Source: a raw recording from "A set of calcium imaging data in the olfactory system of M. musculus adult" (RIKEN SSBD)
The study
In vivo two-photon GCaMP imaging of the adult mouse olfactory system (sensory neuron cell bodies, their axon terminals in glomeruli, mitral/tufted cells), comparing activity during nasal airflow and during odors at several dilutions.

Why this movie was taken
It is one trial of many, not chosen for its content. A living, tracheotomized mouse with GCaMP3 (brighter when calcium rises) in mitral/tufted cells, probably dendrites in glomeruli (inferred), receives valeraldehyde 1:100 (inferred from the label 'Var100') for 12 s under artificial sniffing, one cycle per 0.6 s (inferred). Stimulus times were not recorded; onset near 55 s is an inference from other trials. Both panels show the same 211 x 32 µm strip, 0.66 µm per displayed pixel. Top: gray fluorescence, lightly smoothed. Bottom: dF/F against the 48-53 s mean, 4 µm blur: black no change, red +30%, yellow +80%, white +150% or more, blue -25%, cyan -50%. 273 frames, 0.103 s apart, each the mean of 3 scans, cover 48.0-75.9 s of an 81 s recording. Detector offset was not subtracted; motion and bleaching are uncorrected.

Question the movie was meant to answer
Does mitral/tufted calcium signal change around the odor exposure, and if so where, when and in which direction?

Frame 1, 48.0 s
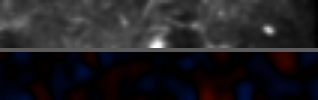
The mitral and tufted cells filmed here are the olfactory bulb's output neurons. Each typically sends an apical dendrite into one glomerulus, where its tuft receives glutamate from sensory axons that share a single odorant receptor. Excitation opens calcium entry routes in the dendrite, and GCaMP3 brightens. Local interneurons can suppress the same cells, so an odor can raise or lower calcium depending on the glomerulus. Airflow alone can also drive these cells, at least partly because sensory neurons are mechanosensitive (PMC7378796), and the artificial sniffing should already supply that drive. Valeraldehyde, expected near 55 s, will test what odor adds or takes away.

For now the network appears to be in its pre-odor state. The diffuse, faintly fibrous GCaMP3 signal is probably neuropil of intermingled dendrites, and the darker gaps are probably vessels or unlabelled cells. Two compact bright profiles, one about 9 µm across and cut by the edge of the strip, the other about 6 µm, may be small cell bodies or thick dendrites cut across; their brightness could reflect high indicator content as easily as high calcium. Weak increases and decreases are scattered without following any glomerulus-like territory, and the bright profiles do not stand out in dF/F. This looks like noise around baseline, although a single frame cannot exclude small sniff-linked activity.

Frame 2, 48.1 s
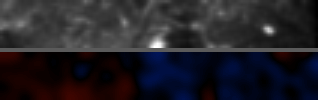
The mitral/tufted network still shows no event that can be called a response, but its weak fluctuations are now organised differently. Over 0.1 s, the neuropil to one side of the large bright profile rises slightly above baseline, while the profile itself and most of the tissue beyond it dip slightly below, where a patchwork had been before.

One possibility is sniff-locked drive: glomeruli with different receptors can follow airflow at different strengths and phases, so neighbouring dendritic territories could be briefly out of step within a 0.6 s cycle. Against this, the dip also spans the dark gap, where there is little indicator to report calcium, and no dendrite or cell body stands out. A slight tissue shift or photon noise could do the same. If airflow is responsible, this split should return every sixth frame or so; a single appearance, well before the expected odor, cannot show that.

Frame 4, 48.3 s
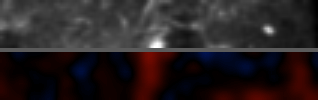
The dendrites around the large bright profile may have had a brief calcium rise, though a small tissue movement explains the change at least as well. Over 0.2 s, a band roughly 20 µm wide, covering the oblique process and the neuropil beside the profile, goes from slightly below baseline to perhaps 15% above. It passes through near-baseline midway, and most of the climb comes in the last 0.1 s. An airflow-driven burst entering a dendrite could do this, because GCaMP3 can begin brightening within about 100 ms.

But the process also looks sharper, as do the fine strands at the dark gap, while a small bright spot in the nearby neuropil dims and the large profile seems to edge toward the rising side. Pulsation or breathing could produce that mix by shifting focus. The earlier side-to-side split has largely dissolved. A calcium rise should decay gradually over the next several frames, whereas movement could reverse at once.

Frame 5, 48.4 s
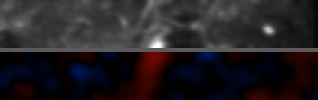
The dendritic territory beside the large bright profile is holding its small rise, which slightly favours a real calcium signal over a momentary jolt. The increase stays near 15% over this further 0.1 s, and its band now slants along the oblique process instead of running straight across the strip. If that process is a mitral or tufted dendrite, a brief airflow-driven burst could load it with calcium, and slow clearance plus GCaMP3's own decay would keep it bright for several frames.

The large profile itself stays near baseline, so it is either a separate cell or not taking part. A focus change lasting longer than one frame would also pick out an oblique fibre, so movement remains possible. Elsewhere the weak rises and dips rearrange or fade, as noise would. Recurrence about 0.6 s later would support sniff-locking, although breathing-linked movement could also repeat.

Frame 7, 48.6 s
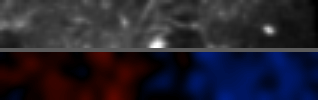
The small rise beside the large bright profile is gone within 0.2 s: about half remains at the midpoint, and the band is now back at baseline. In cortical neurons GCaMP3 signal takes about 0.19 s to halve after a spike train (PMC3465963), so losing nearly all of it in that time looks somewhat fast for calcium alone. My earlier lean toward a dendritic burst looks weaker, and movement or noise likelier.

In its place, the side-to-side split returns with the same polarity: neuropil on one side rises by about 5%, while tissue beyond the dark gap falls by about 8%. It comes about 0.5 s after the first split, near the 0.6 s airflow cycle but roughly a frame early. Dendritic territories driven at different sniff phases could produce this. Yet the dip covers sparsely labelled tissue too, while the small bright profile within it stays near baseline. That could mean its cell is not taking part, but a loss of diffuse background light would likewise barely affect a bright object. One repeat cannot establish sniff-locking.

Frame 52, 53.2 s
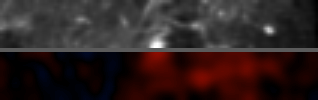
The mitral/tufted network still shows no lasting change before the expected odor, but it is beating in time with the airflow. The territory beyond the dark gap, which dipped at 48.6 s, has risen and fallen every 0.6 s since the start, by about 10% on average. In the latest cycles it fades from about 15% to slightly below baseline over 0.2 s, then returns to about 10% some 0.5 s after the earlier peak. I first called these fluctuations noise; this coherent swing at the sniff rate rules out noise alone.

Sniff-by-sniff glutamate release from mechanosensitive sensory axons could drive such calcium waves, with the opposite side's swing of only 2%, out of step with the far side, reflecting glomeruli less sensitive to airflow. The fall is close to GCaMP3's own half-decay of about 0.19 s (PMC3465963), so its speed does not argue against calcium. Sideways movement at this rhythm stays below about 0.1 µm, but the swing also reaches the sparsely labelled gap and the oblique process, so a rhythmic change of focus may still contribute. An odor response would have to shift the cycle's average or clearly enlarge its swing.

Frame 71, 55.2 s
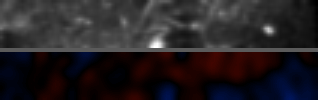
The mitral/tufted network is still in its airflow-paced state, and around the expected odor onset nothing has yet been added or taken away. In the latest cycle, the territory beyond the dark gap climbs from about 5% below baseline to about 12% above in 0.3 s, and the oblique process climbs with it to nearly 20%. Both then fall back close to baseline in 0.2 s. That matches the earlier swing in size and pacing, while the opposite neuropil keeps its weak patchwork.

Sniff-locked sensory input could impose this rhythm on airflow-sensitive glomeruli, and the fall is no faster than GCaMP3 allows. However, a dip now hugs the gap-side flank of the large bright profile, as a slight shift of a steep edge would produce, so movement probably contributes there. The absence of a response is not yet informative: odor must still reach the epithelium, activate receptors and drive the dendrites, and the true onset is uncertain.

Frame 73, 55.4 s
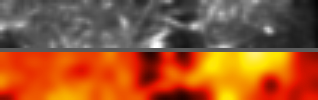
The mitral/tufted network now shows its first strong excitation, probably the start of the valeraldehyde response. Within 0.2 s, calcium signal rises on both sides of the dark gap: the far territory goes from near baseline to roughly 20%, then 70%, passing 100% at its brightest spots, while the previously steady neuropil climbs to about 45%. Both start by 55.3 s, and together they far exceed the airflow swing.

Probably one inhaled pulse of odor made sensory axons release glutamate nearly synchronously, depolarizing the dendrites and opening NMDA receptors and voltage-gated calcium channels. At 1:100, many receptor types may be recruited, which would explain the breadth.

Movement or stray light fits poorly: fine neuropil strands brighten in place, a slender fibre slanting past the large bright profile lights up, the tissue does not jump sideways, and the lower rim of the dark gap stays within about 10% of baseline. The upright oblique process barely rises, so not every labelled structure joins. This weakens my earlier grouping of that process with the far territory. Whether the rise outlasts one sniff is still open.

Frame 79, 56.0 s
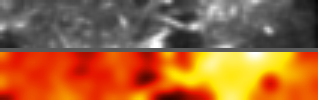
The odor drive now outlasts one sniff, and the two dendritic territories handle it differently. The far territory peaks at about 110% near 55.6 s, sags only to roughly 75% by 55.9 s, then climbs again past 90%. The opposite neuropil peaks about one frame earlier, near 53%, halves to about 27%, and recovers only to 38%. This second rise comes 0.6-0.7 s after the first, as expected if the next sniff delivers another pulse of odor and glutamate.

In the far territory, calcium probably has not cleared before that pulse arrives, perhaps because strong receptor input keeps its dendrites firing. Weaker input or stronger periglomerular inhibition could curtail the other side. Both fall by similar absolute amounts, however, so rhythmic movement may still contribute.

The thin process crossing the gap rises to about 80% and largely stays there, probably a dendrite sharing the far territory's drive. A straight fibre slanting past the large bright profile, scarcely visible before odor, responds too: its lower end reaches 60%, dips to 40% and returns fully, so it is probably another driven dendrite. The small bright profile adds no brightness of its own above its glowing surroundings, so its apparent rise is probably neighbouring neuropil light.

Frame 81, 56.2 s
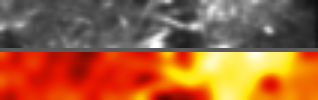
The two dendritic territories are now separating within the second odor-driven sniff. The far territory holds its calcium signal near 105%, just past its crest, while the opposite neuropil slips from just under 40% to about 30%, mostly in the last 0.1 s. Continued glutamate release, or calcium entry that keeps pace with clearance, could sustain the far dendrites. Weaker receptor input or earlier local inhibition could end the other side's drive sooner.

This difference in timing weakens my earlier suggestion that a shared movement lowers both sides together, but it does not exclude movement. A small spot and an oblique strand in the falling neuropil also fade and blur, as a local focus shift would cause, although losing calcium in those strands would dim them too. The process crossing the gap stays near 80%, in step with the far territory, and the fibre slanting past the large profile holds about 60%. The area of the small bright profile reads about 35%, but that is neighbouring light; the profile itself is no brighter than before odor, so its cell probably receives little of this drive.

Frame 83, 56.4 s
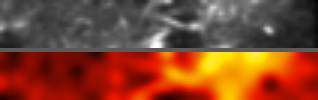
Both dendritic territories are now losing calcium signal together, probably because the second odor pulse is waning before the next sniff arrives. The far territory falls from just over 100% to about 65% in 0.2 s, with most of the loss in the last 0.1 s. The opposite neuropil, already declining, slides from about 30% to just under 20%. What I read at 56.2 s as two territories separating now looks more like a lag of about 0.1 s: the far dendrites hold on slightly longer, then fall too. Stronger receptor input could prolong their firing, and they still keep a large calcium load that the next pulse can build on.

Both declines are compatible with calcium clearance and GCaMP3 decay, since the indicator itself halves in about 0.19 s in cortical neurons (PMC3465963). The process crossing the gap dims to about 60%, and the slanting fibre to 40%. A widely shared loss is therefore what a shared end of the sniff's glutamate pulse would give, without needing movement, though a rhythmic focus change could add to it. The drop over the small bright profile mirrors its surroundings. A rebound near 56.6 s would fit the sniff rhythm, though not separate the two causes.

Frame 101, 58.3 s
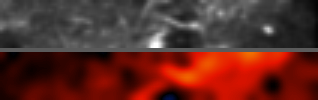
The odor still excites the dendrites, but each sniff now reaches a lower peak. The far territory tops out near 75% around 57.9 s, against about 110% on the first odor sniff, and falls to about 30% at this cycle's low. The opposite neuropil peaks near 22% and drops below 10%. Adaptation of the receptor neurons could cause the decline, and after a 30 s odor in anesthetized mice most glomerular habituation was indeed traced to the periphery (PMC4585128). Growing inhibition of the axon terminals or of the mitral/tufted tufts could do it too; the movie cannot separate these.

The far territory's swing, about 45%, is roughly three times the airflow swing before odor, so valeraldehyde both raises the average and enlarges the response to each sniff. More than halving in 0.3 s fits GCaMP3's decay. The process crossing the gap falls with it, from about 65% to 40%, as does the fibre slanting past the large profile, from 50% to 25%. Both beat with the far territory as dendrites under the same sniff drive would. Only the gap-side flank of the large profile dips below baseline, probably because the tissue is drifting slowly under a steep edge.

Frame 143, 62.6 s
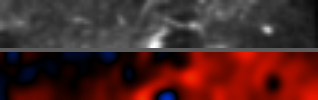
The odor response is adapting unequally: the far dendrites are still driven on each sniff, but the opposite neuropil has lost nearly all of its excitation although valeraldehyde is probably still flowing. In the latest cycle the far territory peaks near 45%, against about 75% at 57.9 s, and falls to about 11% before rising again. Its swing has shrunk less, from about 45% to 35%, than its average, which has dropped from nearly 50% to under 30%. What has mainly faded is the calcium carried over between sniffs. Receptor-neuron adaptation or growing inhibition could leave a shorter drive per sniff, letting calcium clear further before the next pulse.

The opposite neuropil averages only about 4% above baseline, with scattered patches just below it, so there is no net inhibition to explain. The process crossing the gap still peaks near 55% and falls to 25%, in step with the far territory. The fibre slanting past the large bright profile swings between 25 and 45% and has adapted least. The depressed gap-side flank of that profile is probably slow drift: the tissue has moved nearly 1 µm since odor onset, which a steep bright edge would register as a loss.

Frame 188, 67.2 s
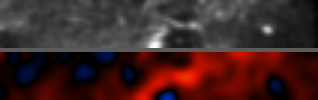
The far dendrites have settled into a reduced but persistent odor response, with the 12 s of valeraldehyde due to end about now. Their latest cycles run from roughly 10% to 40% above baseline, against about 45% at the peak at 62.6 s. The swing, near 30%, remains more than twice the pre-odor one, and the average still sits about 25% up. Adaptation has therefore nearly levelled off without removing the drive: each sniff still delivers more excitation than airflow alone did. Receptor neurons that keep part of their sensitivity, or inhibition that has reached a balance with their input, could hold such a plateau.

The opposite neuropil stays within a few percent of baseline, showing neither lasting excitation nor convincing inhibition. The process crossing the gap still swings between 20 and 50%, and the fibre slanting past the large bright profile between 20 and 40%, so these dendrites keep more of their first response than the neuropil at either end. Slow drift explains the depressed flank of the profile but not the rhythmic rise of this fibre. No step yet marks odor offset.

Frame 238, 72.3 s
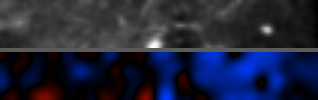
The odor drive has ended and the far dendrites have dropped into a low-calcium state. After the sniff that peaked near 67.0 s no comparable rise follows: the territory halves in about a quarter of a second, crosses baseline at 67.4 s, about 12 s after onset, and reaches 13% below by 67.8 s. It now lies about 15% down, after a low near 20% at 71.5 s. The fibre slanting past the large profile and the process crossing the gap fade at the same moment.

The airflow rhythm has weakened, not stopped. In the far territory the 0.6 s swing has shrunk from about 10% before odor to 2%, yet the upright oblique process still swings by 9% with its old timing. Sniffing therefore probably continues, and the far dendrites have become less responsive to it. Because the baseline includes sniff-driven calcium, adapted receptor neurons or lasting inhibition could produce both the dip and the weak swing.

The opposite neuropil is only about 2% down, which argues against uniform bleaching. Bright dendritic spots in the far territory fade and uncover an oblique strand. The same happens after odor in repeat trials whose drift differs, so lost calcium signal is likelier than a focus shift.

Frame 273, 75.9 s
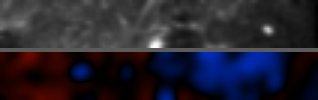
The far dendrites stay in their low-calcium state, but they are beginning to follow the airflow again. They remain about 8-15% below baseline through the latest cycle, less depressed than the 15-20% around 72 s. Their 0.6 s swing has regrown to about 6%, from 2% after odor ended and about 10% before it. No odor excitation returns.

Recovering receptor neurons, or fading inhibition of their terminals or of the dendrites they drive, would restore both the level and the rhythm slowly like this; the movie cannot decide between them. A deficit lasting more than 8 s is too long for indicator decay, so the input or its effect must have stayed low.

The opposite neuropil moves from about 2% below to 3% above baseline in the last half second. That is little more than its usual swing, so release from inhibition is possible but unproven, and the far oblique strand blurs at the same time, as drift or a focus change would cause. The area of the small bright profile sits about 10% down, mostly following its surroundings, which is consistent with a cell that received little of the odor drive.

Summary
Mitral and tufted cells collect glutamate from sensory axons in their glomerular dendrites, and GCaMP3 reports the calcium that follows. Before odor, the far territory swung by about 10-15% every 0.6 s, consistent with airflow drive plus some movement. From about 55.3 s, both territories brightened within 0.2 s. The far side peaked near 110% around 55.6 s and the opposite neuropil near 53%. Sniff-paced pulses continued but adapted unequally: the opposite side was within a few percent of baseline by 62.6 s, while the far side settled to swings of about 30% around a 25% lift that lasted until the end.

The tissue beside the large bright profile proves to be a straight fibre slanting past it, probably a dendrite. It steps up at 55.3 s, keeps more than half of its early response and fades from 67.3 s. The far territory crosses baseline at 67.4 s and stays 10-20% below it to the end, with its sniff rhythm first cut to about 2% and later regrowing to 6%.

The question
Largely answered for this stimulus. Calcium signal clearly rises around the inferred exposure. The increase is strongest in the far territory and the process crossing the gap, weaker in the opposite neuropil, and best sustained in the slanting fibre. The frames from 55.3 to 56.0 s show the onset, 58.3 and 62.6 s the adaptation, and 67.3 to 67.8 s the offset, 12 s after onset, which supports the inferred timing. Three repeat trials show the same onset, adaptation and offset within about 0.3 s. A decrease follows in the far territory, 16-18% below baseline in all four trials, but convincing suppression during odor does not appear. Lateral drift was slow, about 1 µm, without a jump at onset or offset, so movement does not explain these steps. Valve times, a blank-air trial and depth-resolved motion correction are missing, so odor specificity and the exact size of the changes remain open.

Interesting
First, adaptation differs over tens of micrometres: late in the odor the far territory keeps about a quarter of its early response, the crossing process and the slanting fibre about half, the opposite neuropil less than a tenth. The order largely repeats in the other trials. Different receptor inputs or local inhibition could explain it; a peripheral share is plausible, since glomerular habituation to a 30 s odor was traced to sensory neurons (PMC4585128). I am fairly sure of the difference, less of its cause. Imaging axon terminals and dendrites in two colours would test it.

Second, the far territory falls below baseline after odor and hardly follows the sniff. Sniffing probably did not stop, because the oblique process keeps its 0.6 s rhythm with unchanged timing. Adaptation or lasting inhibition is therefore likelier. Confidence is moderate, since the remaining rhythm could be partly mechanical. Recording airflow and blocking GABA receptors locally would help.

Third, the small bright profile adds no light of its own while its surroundings more than double. It may be an unresponsive cell, or one with so much GCaMP3 that its calcium changes are blunted. Confidence is moderate; checking for indicator in its nucleus and trying other odors would test this.

